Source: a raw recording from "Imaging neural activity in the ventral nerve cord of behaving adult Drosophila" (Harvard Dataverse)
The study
The authors open the dorsal thorax of adult flies to image nerve cord neurons and neck-connective axons by two-photon microscopy while the tethered fly moves its legs on a spherical treadmill.

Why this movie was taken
It is one whole trial of many, collected to assess Moonwalker Ascending Neurons (MANs), which project from nerve cord to brain; their natural activity was unknown. Adult female, MAN > GCaMP6s, tdTomato. Left: x-z cross-section of the neck connective. Cyan, GCaMP6s (calcium); red, tdTomato (activity-independent); white, both. Cyan rising relative to red reports calcium; shared changes or shifts suggest tissue motion, which is not corrected. A dorsal and a ventral pair are labelled by the line, but spots are not individually identified and may include other axons; the fly's left/right is unrecorded. 0.104 µm/px horizontally; vertical is depth, scale unknown. Right: infrared side view, one snapshot per frame, so steps and walking direction are not resolved; yellow tint marks movement during that frame; black where video is missing (covers 0.8-245.4 s). 300 frames, 0.821 s apart, each the mean of 2 scans, smoothed, fixed contrast. Air puffs at 90.9, 92.7, 96.5, 101.7, 116.8, 125.3, 127.5, 129.9, 156.3, 186.2, 192.6, 194.2, 196.6, 215.4, 220.6, 222.4 s. No control group.

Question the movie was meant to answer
Does calcium in the labelled axons change during the trial, in which spots, and how does any change relate to the fly's movements?

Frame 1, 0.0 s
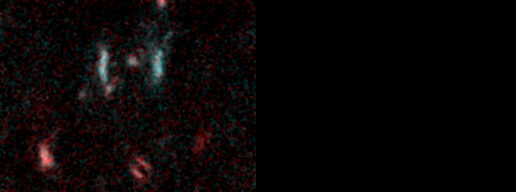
The neck connective is the cable carrying all axonal traffic between the fly's brain and its ventral nerve cord, and here it is cut optically in cross-section, so each labelled axon appears as a spot. Moonwalker Ascending Neurons run through it toward the brain, placed to report on what the nerve cord's leg circuits are doing. In other work, activating neurons in the moonwalker line drives backward walking, but what these ascending cells naturally signal is the open question. When an axon fires, calcium enters through voltage-gated channels and GCaMP6s brightens, rising within a fraction of a second and decaying over a second or more. tdTomato ignores calcium and so controls for tissue movement. Air puffs, starting at 90.9 s, will startle the fly.

At the start, two axon profiles flanking the midline carry strong GCaMP6s relative to tdTomato. Their symmetry suggests a bilateral pair, possibly the dorsal MANs; their vertical stretch is probably mostly axial blur. Small spots near them carry both proteins, while the deeper spots are tdTomato-dominated, indicating little calcium or little GCaMP6s. One frame cannot separate ongoing firing from high expression or resting calcium, so this is only a baseline. The fly's behaviour is unknown because the video has not begun.

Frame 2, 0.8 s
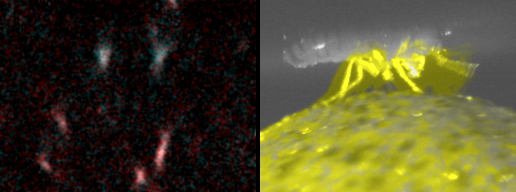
The fly is moving vigorously on its own, well before the first puff: its legs have swept through wide arcs and the ball's surface has moved beneath them, consistent with walking or pushing, though one snapshot cannot give direction.

Its neck connective is moving too. The deep tdTomato-rich profiles have shifted and changed shape, and the small spot between the bright pair has left view. Because tdTomato ignores calcium, this rearrangement is mechanical, probably from muscle contraction and body strain tugging on the cord. The paired axons stay near their earlier positions but look shorter, so their stretch at the start was probably partly motion during the scan, not mostly axial blur as I suggested.

The pair also looks less GCaMP6s-dominated, which could mean calcium is falling, but a shift of the optical section could do the same. So movement is not accompanied here by an obvious calcium rise in either axon, and activity before the video began is unmatched to behaviour.

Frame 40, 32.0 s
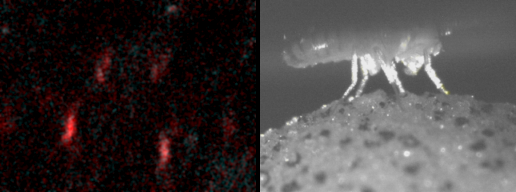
The fly walks or pushes through about 22 s, then stands with its legs planted from 24 s. Calcium in the paired axons has fallen, but not because the fly stopped: by 5.7 s, while its legs are still sweeping, both have lost most of their GCaMP6s signal yet keep visible tdTomato, and they stay low into rest. Because tdTomato persists, this supports a real calcium fall over a shifted section, and suggests that the strong GCaMP6s at the start was elevated calcium, not just high expression. The axons were probably driven by something briefer than leg movement, perhaps an event before the video began.

Both deep axons behave differently, carrying more calcium during movement than at rest. One nears balance with tdTomato at 3.3 to 4.1 s and again at 15.6 s, is still raised as the legs stop at 23 s, and has fallen about threefold by 26 to 27 s. Its contralateral counterpart peaks more weakly at 9 to 10 s and ends as far below that peak. The few seconds of decline after stopping fit indicator decay. Their profiles distort during movement, so peak sizes are uncertain, but the steady low ratio at rest makes movement-related activity probable.

Profiles remain elongated in the still fly, so axial blur contributes more than I allowed at 0.8 s.

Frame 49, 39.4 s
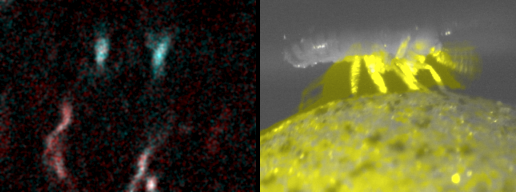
The labelled axons become active in sequence as the fly resumes leg movement, with no puff delivered. At 36.1 s the legs and ball are already moving and the deep profiles are distorted, yet still dominated by tdTomato, so mechanical strain alone does not produce the GCaMP6s signal. By 36.9 s one deep axon carries strong GCaMP6s and its contralateral counterpart a weaker rise, with both near their resting positions. This strengthens the earlier link between deep-axon calcium and movement.

The bilateral pair follows within about 2 s. It begins to leave its resting level at 36.9 to 37.8 s and is GCaMP6s-rich in both axons by 38.6 s, when the ball has nearly stopped while the legs still work and the hind legs are drawn up under the body. The ball is driven hard only at 39.4 s, when the pair is slightly brighter and the deep GCaMP6s bias has faded. Opposite changes in the two sets argue against a global artefact. The pair probably shares an input from nerve cord circuits engaged by something more specific than movement onset, perhaps a leg action that strains against the ball without turning it much. Movement and pair calcium can therefore coincide, which weakens my guess that an unseen event drove the initial signal.

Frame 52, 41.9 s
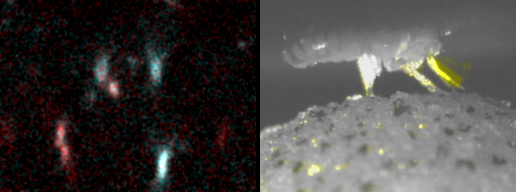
One deep axon becomes active as the fly's leg sweeping winds down. At 39.4 and 40.2 s, with the legs and ball moving strongly, this axon is bent and tdTomato-rich; by 41.0 s GCaMP6s dominates it, and it stays bright at 41.9 s as a compact profile, when the ball has nearly stopped. A signal that outlasts the distortion is probably a real calcium rise. Its contralateral counterpart stays tdTomato-dominated throughout, so the drive is one-sided, perhaps from circuits for particular legs or a postural change. I tied deep-axon calcium to movement, but vigorous movement alone did not raise it here; a change in action may fit better.

The bilateral pair stays GCaMP6s-rich as movement subsides, although one axon now shows a weaker bias. Slow indicator decay could explain some of this, so continued firing is uncertain. At 41.9 s the hind legs are held together beneath the body while front legs still move, possibly grooming, though one snapshot cannot show this.

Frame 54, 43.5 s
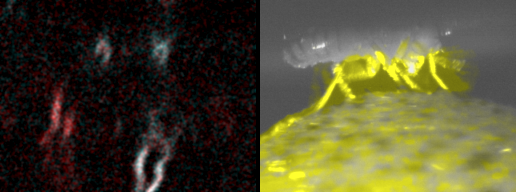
The deep axon's calcium is falling as the fly goes back to vigorous leg movement, again without a puff. At 41.9 s GCaMP6s dominated it; by 42.7 s, with the legs sweeping and the ball turning, the two proteins are closer to balance, and by 43.5 s they are nearly even. Its contralateral counterpart stays tdTomato-dominated. Decay of GCaMP6s after a brief burst would explain this fall. Restarting movement has not re-excited either deep axon, which weakens the link to movement onset and fits better with a signal tied to the preceding pause or posture change.

The bilateral pair also dims and drifts toward balance, so its calcium is probably falling too, though both proteins are smeared by motion and the size of the drop is uncertain.

The connective is being jolted hard: axons appear doubled or looped, probably because the two averaged scans caught them in different places, not because more axons have appeared.

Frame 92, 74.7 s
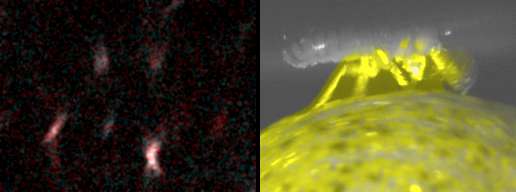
The bilateral pair fires in separate bursts, and each begins as ball motion drops while the legs keep working. In the first, both axons climb from 54.2 s, with the ball barely turning from 52.5 to 56.6 s and the hind legs still repositioning; calcium peaks at 57.5 to 59.1 s and has ebbed by 64.0 s, during fast ball rotation. In the second they rise from 66.5 s, around another slowing at 65.7 to 68.1 s, peak at 69 to 69.8 s and turn tdTomato-leaning by 74.7 s, again while the ball is driven hard. No puff has been given, so the drive is internal. The profiles are doubled by motion at times, but tdTomato does not rise with GCaMP6s, so the signal is probably calcium. Rising and falling together, the two axons probably share a nerve cord input for a bilateral leg action other than fast running, perhaps pushing or bracing.

The deep axons trade dominance. The one active earlier stays GCaMP6s-richer at 48.4 s, fires strongly at 51.7 to 52.5 s as the ball stops, and fades by 54.2 s. Its counterpart becomes richer at 62.4 to 64.0 s and at 69.8 s before fading by 74.7 s. The first event strengthens a link with slowing, but the switch to the other axon arises during movement. Perhaps these axons carry side-specific signals, such as turning or asymmetric leg use, which the side view cannot test.

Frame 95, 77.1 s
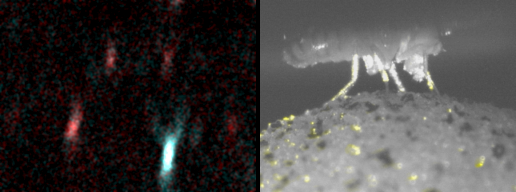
One deep axon fires strongly as the fly stops moving, while its contralateral counterpart stays tdTomato-dominated. At 75.5 s, with the legs sweeping and the ball turning, this axon is stretched and its two proteins are not far from balance. By 76.3 s, as the ball slows, GCaMP6s dominates. It is brighter still at 77.1 s, when the legs are planted and the profile is compact. Refocusing may add brightness in both channels, but not such a one-sided ratio shift, so calcium has probably risen sharply. Because the rise starts before movement has fully ended, the axon could be reporting the act of stopping or a leg's loading in the new stance, rather than stillness itself.

This is the axon that rose at 41.0 s and at 51.7 to 52.5 s, each time as movement waned, so its link to slowing is now repeated. The stop at 23 s brought no such burst, so stopping alone may not be enough. The bilateral pair stays low and tdTomato-leaning, so its bursts are probably driven separately. No puff has been given.

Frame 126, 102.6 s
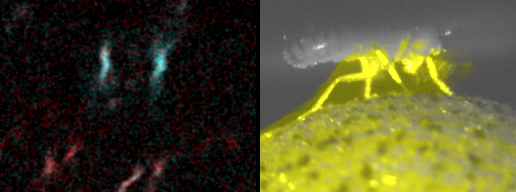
The deep axon's calcium rises again while the fly stands, so it reports more than the act of stopping. GCaMP6s falls below balance with tdTomato by 81.3 s, partly recovers at 83.7 to 85.4 s and dominates again at 88.7 to 90.3 s, with the legs planted and only slight limb movement. The axon is bent at 81.3 s despite the outward stillness, so internal strain may exaggerate that dip. A leg adjustment or load change could drive the rise. Its contralateral counterpart stays tdTomato-rich until a modest shift toward balance at 94.4 s.

The bilateral pair is low throughout standing, then rises briefly to near balance at 92.8 s, as the fly shifts its legs after the first puff, and sinks back by 96.1 s. A full burst follows the 96.5 s puff. Both axons climb from 97.7 s and keep climbing to 101.0 s, while the ball slows to a near standstill and a hind leg works far behind the body. They are therefore already at their peak when the fourth puff comes at 101.7 s, and at 102.6 s, with the ball driven again, they are still GCaMP6s-rich but not higher, while the deep axons are tdTomato-dominated. The pair is probably driven by a leg action that the earlier puffs may provoke, rather than by air contact itself.

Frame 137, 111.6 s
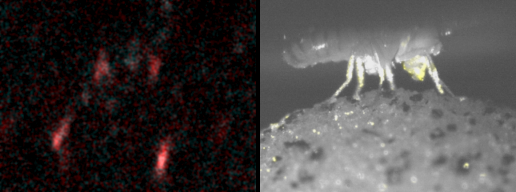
The bilateral pair's burst ends while the fly is still running or pushing hard, so its drive again switches off before movement does. GCaMP6s still dominates, though dimly, at 104.2 s, is close to balance with tdTomato by 105.9 to 106.7 s, and gives way to it by 108.3 s. This fall over a few seconds is what GCaMP6s decay after a brief burst would produce. The ball's texture is streaked at 106.7 and 108.3 s, suggesting fast rotation, so speed alone probably does not excite these axons.

The deep axons both shift toward balance at 104.2 s, as the pair fades, then drift back to tdTomato dominance by 110.0 s. This modest rise is bilateral, unlike the one-sided events before, but motion makes it tentative.

At 111.6 s the fly stands with legs planted and both deep axons stay tdTomato-dominated. Stopping is therefore not sufficient to excite them, and the 77.1 s event may have depended on a particular posture or leg load, unless a brief response was missed.

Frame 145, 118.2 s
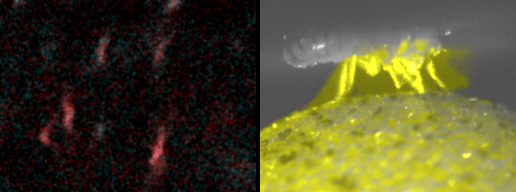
The puff at 116.8 s sets the fly moving without a clear calcium response in any of the four tracked axons. The fly stands with its legs planted through 115.7 s; by 117.4 s, 0.6 s after the puff, its legs are sweeping and the ball is turning. The bilateral pair and both deep axons are still tdTomato-dominated, so neither air contact nor movement onset alone drives them quickly. At 118.2 s the pair is slightly closer to balance, too small and blurred a shift to call a burst, although one could be starting.

The connective is strained even while the fly stands. Its deep profiles are split at 112.4 and 114.9 s but more compact at 115.7 s, with tdTomato dominating throughout. Small movements under the head, probably of the mouthparts, may tug on the neck.

Small GCaMP6s-richer profiles come and go near the midline, probably other labelled processes carried through the section, so their calcium cannot be followed.

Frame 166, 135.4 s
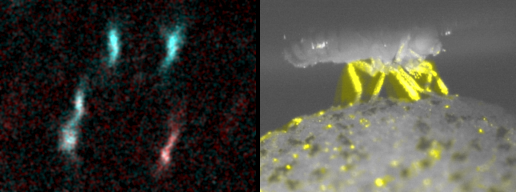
One deep axon and the bilateral pair are activated at different times, so they are probably driven by different events. This deep axon is the counterpart of the one that fired at 77.1 s. With the fly moving hard and the ball streaked at 121.5 s, tdTomato dominates all four tracked axons. By 123.1 to 123.9 s, still in fast movement, the deep axon is near balance, and at 125.6 to 126.4 s GCaMP6s dominates, as the ball slows and a hind leg stretches far back. The other deep axon and the pair stay tdTomato-rich. The rise starts before the 125.3 s puff and before the slowing, so neither initiated it, although slowing or the new posture may have strengthened it. The signal falls by 129.7 s and recovers from 130.5 to 132.2 s while the fly is moving hard again, so deceleration is not required.

The pair, unresponsive at 126.4 s, jumps from rest at 131.4 s to a strong signal in both axons by 133.0 to 133.8 s, starting about 3 s after the last puff. At 133.0 s the ball has slowed and the front legs are bunched; by 135.4 s it is almost still although the legs move, and the pair is as bright as during fast ball motion at 133.8 s. Ball rotation is therefore not needed, as in earlier bursts that rose while the ball slowed. A coordinated leg action, perhaps a push, is a better guess. The other deep axon gains GCaMP6s only briefly, at 133.0 s.

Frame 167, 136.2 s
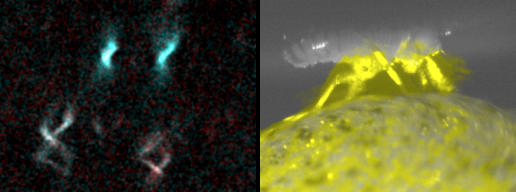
The bilateral pair stays strongly active as the fly goes from moving its legs on a nearly still ball to driving it hard, but gains no further calcium. GCaMP6s relative to tdTomato in both axons jumped between 132.2 and 133.8 s and has been on a plateau since; at 136.2 s it is essentially where it was at 135.4 s. Motion has bent both profiles, which makes the signal look more concentrated, but tdTomato stays weak, so the bias toward GCaMP6s is not mechanical. Because calcium is equally high with the ball almost still and with it streaked, these axons are not reporting ball speed. They could report a maintained action, such as pushing or bracing, that spans both. No puff has come since 129.9 s.

The deep axons do not share the pair's strong bias. The active one stays at or slightly above balance, and its counterpart shifts modestly from tdTomato dominance toward balance. Both are now crossed or looped by tissue motion, so neither supports a new calcium event.

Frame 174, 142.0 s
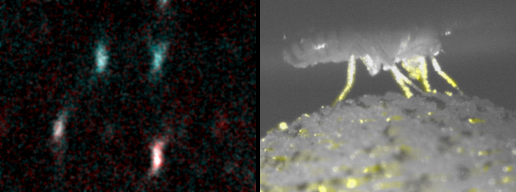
The bilateral pair keeps firing, probably repeatedly, across several seconds of stop-and-go leg movement, then winds down. Both axons stay strongly GCaMP6s-dominated from 136.2 to 140.3 s, through fast ball rotation, a slowing from 137.9 to 139.5 s and another surge at 140.3 s. Indicator decay after a single burst would probably not hold the signal this high, so a sustained bout or state spanning several leg actions fits best. Both axons begin to dim at 141.2 s while the legs still sweep, and are weaker but still GCaMP6s-rich at 142.0 s, when the fly has almost stopped.

The deep axon that rose before the pair also stays raised, slightly GCaMP6s-dominated until 139.5 s and near balance at 140.3 to 142.0 s. Its counterpart gains GCaMP6s modestly, reaching balance at 138.7 s around the slowing, then leans back toward tdTomato as fast movement resumes. Three of the four axons are thus active together here, unlike in the one-sided deep events. The stop at 142.0 s brings no new rise in either deep axon, again showing that stopping alone is not enough. No puff occurs here, so the drive is probably internal.

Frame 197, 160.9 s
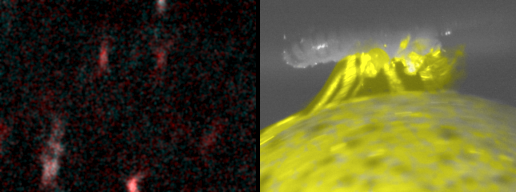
All four axons fall to low calcium while the fly stands, then a single deep axon responds after the 156.3 s puff. With the legs planted, the bilateral pair drops from GCaMP6s-rich at 142.0 s to below balance by 145.3 s and clear tdTomato dominance by 148.6 s, probably because its firing has stopped and the indicator is decaying. Both deep axons also become tdTomato-dominated by 145.3 s, completing the decline from their raised calcium during the stop-and-go movement, and all four then stay low for as long as the fly stands.

By 157.6 s, 1.3 s after the puff, the fly is moving hard and one deep axon, the one active from 132 to 140 s, has shifted toward balance, its profile compact and little displaced. Its looped counterpart stays tdTomato-rich. This one-sided rise comes as movement resumes, so slowing is not required; a leg-specific action is possible. After the 116.8 s puff the same axon rose only slowly, over about 6 s of movement, so the prompt response is not fixed. It persists at 160.9 s, blurred by motion. The pair stays low through this renewed movement, so vigorous movement again does not suffice.

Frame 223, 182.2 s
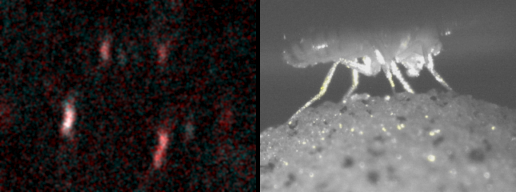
The bilateral pair and the two deep axons fire at different times, with no puff since 156.3 s, so the drive is internal. One deep axon, tdTomato-rich at 163.4 s, climbs to balance by 169.1 s during fast ball rotation, while the other stays raised. The pair remains tdTomato-dominated through that running up to 170.8 s. Both its axons gain GCaMP6s at 171.5 s, when the ball has slowed and a hind leg reaches far back, and are strongly active to 174.8 s during slower, leg-driven ball motion. As at 54 to 57 and 133 s, the pair prefers something other than fast running, perhaps pushing or a change of gait. A stretched hind leg came without pair activity at 126.4 s, so that posture alone does not explain it.

As the pair ignites, the deep axon that climbed during running is briefly GCaMP6s-rich, at 172.4 s, then returns to tdTomato. The pair begins to fade by 177 s, and from 176.5 to 180.6 s the other deep axon, the one that rose after the puff, is mostly GCaMP6s-dominated while the legs still move. This is a one-sided calcium rise, although motion stretches the profile, and the two deep axons have again exchanged dominance.

By 182.2 s the fly stands and the pair is low, while the last deep axon is still decaying toward tdTomato, as indicator decay after firing would produce.

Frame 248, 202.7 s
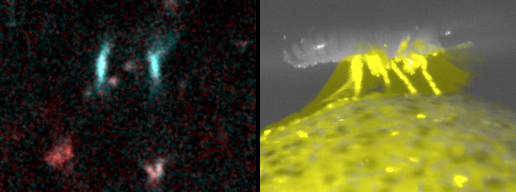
The bilateral pair fires a strong new burst, but only after the fly has been moving for a few seconds. After the single puff at 186.2 s, the fly changes stance and by 188.8 s moves mainly a front leg, while all four axons stay tdTomato-dominated. Between 192.1 and 197.0 s, as three more puffs arrive, it goes from standing to vigorous movement, yet the pair remains low. Both axons start to rise at 198.7 s, about 2 s after the last puff, reach near balance at 199.4 s and are strongly GCaMP6s-dominated from 201.1 s. The steep part of the rise again spans a dip in ball motion, at 200.3 s, with the hind legs drawn in and still working. By 202.7 s the ball is moving strongly and the signal is just past its peak, so this burst fits the preference for slower, leg-driven motion that I proposed at 182.2 s. Earlier puff clusters also preceded bursts, so repeated puffs may promote a state or action that recruits the pair, although it also bursts spontaneously.

The deep axon still near balance at 182.2 s falls to tdTomato dominance by 185.5 s, a completed decay. Its counterpart shifts toward balance by 199.4 s, reaches it at 201 to 202 s and is slipping back at 202.7 s, probably a modest one-sided calcium rise, though its profile is distorted.

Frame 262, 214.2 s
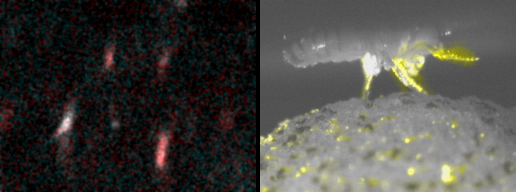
The bilateral pair's burst ends well before the fly stops, so its drive again switches off during movement. Both axons are still GCaMP6s-rich at 204.4 s, close to balance with tdTomato at 206.8 s and tdTomato-dominated by 210.1 s, although the legs and ball move vigorously throughout. That decline over several seconds fits firing that has ceased and an indicator that is decaying.

One deep axon, the one that fired at 126.4 and 178.9 s, becomes active just before the fly slows. It is tdTomato-rich through 211.0 s, but at balance by 211.8 s, a more than twofold relative gain in one frame, while the ball is still driven hard, and it stays there at 212.6 s as ball motion begins to drop. By 214.2 s, with the ball almost still and a front leg held forward, it has slipped slightly toward tdTomato. Its counterpart loses its modest GCaMP6s signal and ends strongly tdTomato-dominated, so the rise is one-sided and not a shared mechanical shift. As at 123 to 126 s, this axon's rise leads the slowing rather than following it, so it could report an action that brings the fly to a halt, or a leg-specific posture change. No puff occurs here, so this is internally timed.

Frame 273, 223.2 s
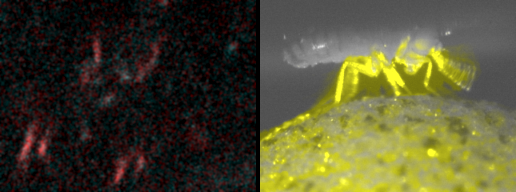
The deep axon that was active as the fly slowed returns to low calcium, and all three puffs here coincide with or precede movement without a burst in the bilateral pair. Around the first puff, at 215.1 to 215.9 s, the legs sweep and the ball turns while this axon stays below or near balance. It turns tdTomato-rich over the next few seconds as the fly slows and stands, as indicator decay would produce.

Its counterpart shifts from tdTomato dominance toward balance at 216.7 s, during the slowing, then fades through 217.5 s to low by 220.0 s. Its profile is compact, so this may be a brief calcium rise in the other axon, but it is small. If real, slowing does not always recruit the same side.

The 220.6 s puff is followed by about a second of leg sweeping and ball motion that ends in a new stance. By 223.2 s, 0.8 s after the last puff, the fly drives the ball hard, yet all four axons remain tdTomato-dominated, though doubled by motion. Earlier bursts trailed puff clusters by seconds, so a delayed one is still possible.

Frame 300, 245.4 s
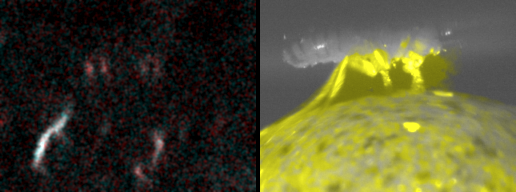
The two deep axons become active alternately while the fly moves continuously, so stopping is not needed to excite them. Both are tdTomato-dominated at 226.5 s, although the ball is spinning fast, and both drift toward balance over the next several seconds. The axon that fired at 212.6 s is then GCaMP6s-dominated at 233.2 to 234.0 s, just after ball motion dips. By 235.6 s dominance has passed to its counterpart, which is strongest at 240.6 s while the first is strongly tdTomato-rich. By 245.4 s the roles have reversed again. The profiles stretch and bend, but opposite ratio shifts cannot come from a shared displacement, so calcium has probably risen on one side, then the other, then the first. This supports the side-specific signal suggested at 74.7 s, perhaps turning or asymmetric leg use, which the side view cannot test.

The bilateral pair is low for most of this movement but fires one small burst. Both axons rise about threefold relative to tdTomato, to near balance, at 238.9 to 240.6 s, and fall again by 242 s. This comes about 16 s after the last puff and during fast ball motion, unlike most earlier bursts, so the final puff cluster had no prompt effect on the pair, and slowing is not an absolute requirement. Across this single trial, its bursts accompany only some bouts of movement.

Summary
Moonwalker Ascending Neurons carry signals from the nerve cord's leg circuits to the brain, through the neck connective. When they fire, calcium enters and GCaMP6s brightens relative to tdTomato, then decays over seconds.

A bilateral pair, possibly the dorsal MANs, was GCaMP6s-rich at 0.0 s, before the fly could be seen, and low by 5.7 s. Both axons then rose almost in lockstep (correlation 0.95), with bursts starting near 38, 54, 67, 98, 133, 171 and 199 s and smaller rises at 92.8 and 239 s, probably through shared input. They were low in sustained rest and often during vigorous movement.

Two deeper axons, perhaps the ventral pair, were only weakly correlated (0.19). One peaked at 36.9, 41.0, 52, 76 to 92, 172.4 and 240.6 s, mostly as movement started or waned, but also during standing. The other peaked at 126, 132 to 140, 176 to 181, 212, 233 and 245.4 s, during movement or just before slowing.

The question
The movie answers this partly. Calcium very probably changes in all four tracked axons, because GCaMP6s and tdTomato change ratio rather than merely shifting together. The pair bursts during some bouts of leg movement: compare 118.2 s, when it is tdTomato-rich during movement, with 135.4 and 202.7 s. Most bursts rise around a drop in ball motion while the legs keep working (38.6, 55, 67, 99 to 101, 133, 171.5, 200.3 s) and decline in fast running (106.7, 210.1 s). Movement, ball rotation or a puff alone does not suffice. The deep axons change more one-sidedly (77.1, 126.4, 245.4 s), without one consistent behaviour. Walking direction is unresolved, so backward walking cannot be tested here; a later study reports that MANs encode pushing and backward walking more prominently than forward walking (PMC10076225). Spot identities are uncertain, the tissue moves, and this is one trial without a control.

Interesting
First, the pair seems to ignite when the legs work but turn the ball little, and it stays high through stop-and-go movement from 133.8 to 140.3 s, so it may signal a sustained action such as pushing rather than speed. The tendency beats time-shifted versions of this trial and appears in another fly's trial, but not in two trials of a third fly. My confidence is moderate to low; classifying pushing from high-speed leg video and measured ball rotation, and silencing the axons, would test it.

Second, the deep axons exchange dominance, notably from 172.4 to 178.9 s and 233 to 245.4 s. They could report turning or asymmetric leg use. I am fairly sure of the exchange and unsure of its meaning; three-dimensional leg tracking with motion-corrected ratios would test it.

Third, pair bursts began within about 3 s of a puff three times (98, 133, 199 s), but the final cluster had no prompt effect, and most other bursts came without recent puffs. Bursts also occur in other flies' trials without any puff. Puffs may promote movement that permits bursts. My confidence is low; randomised puff trains compared with no-puff trials would test it.

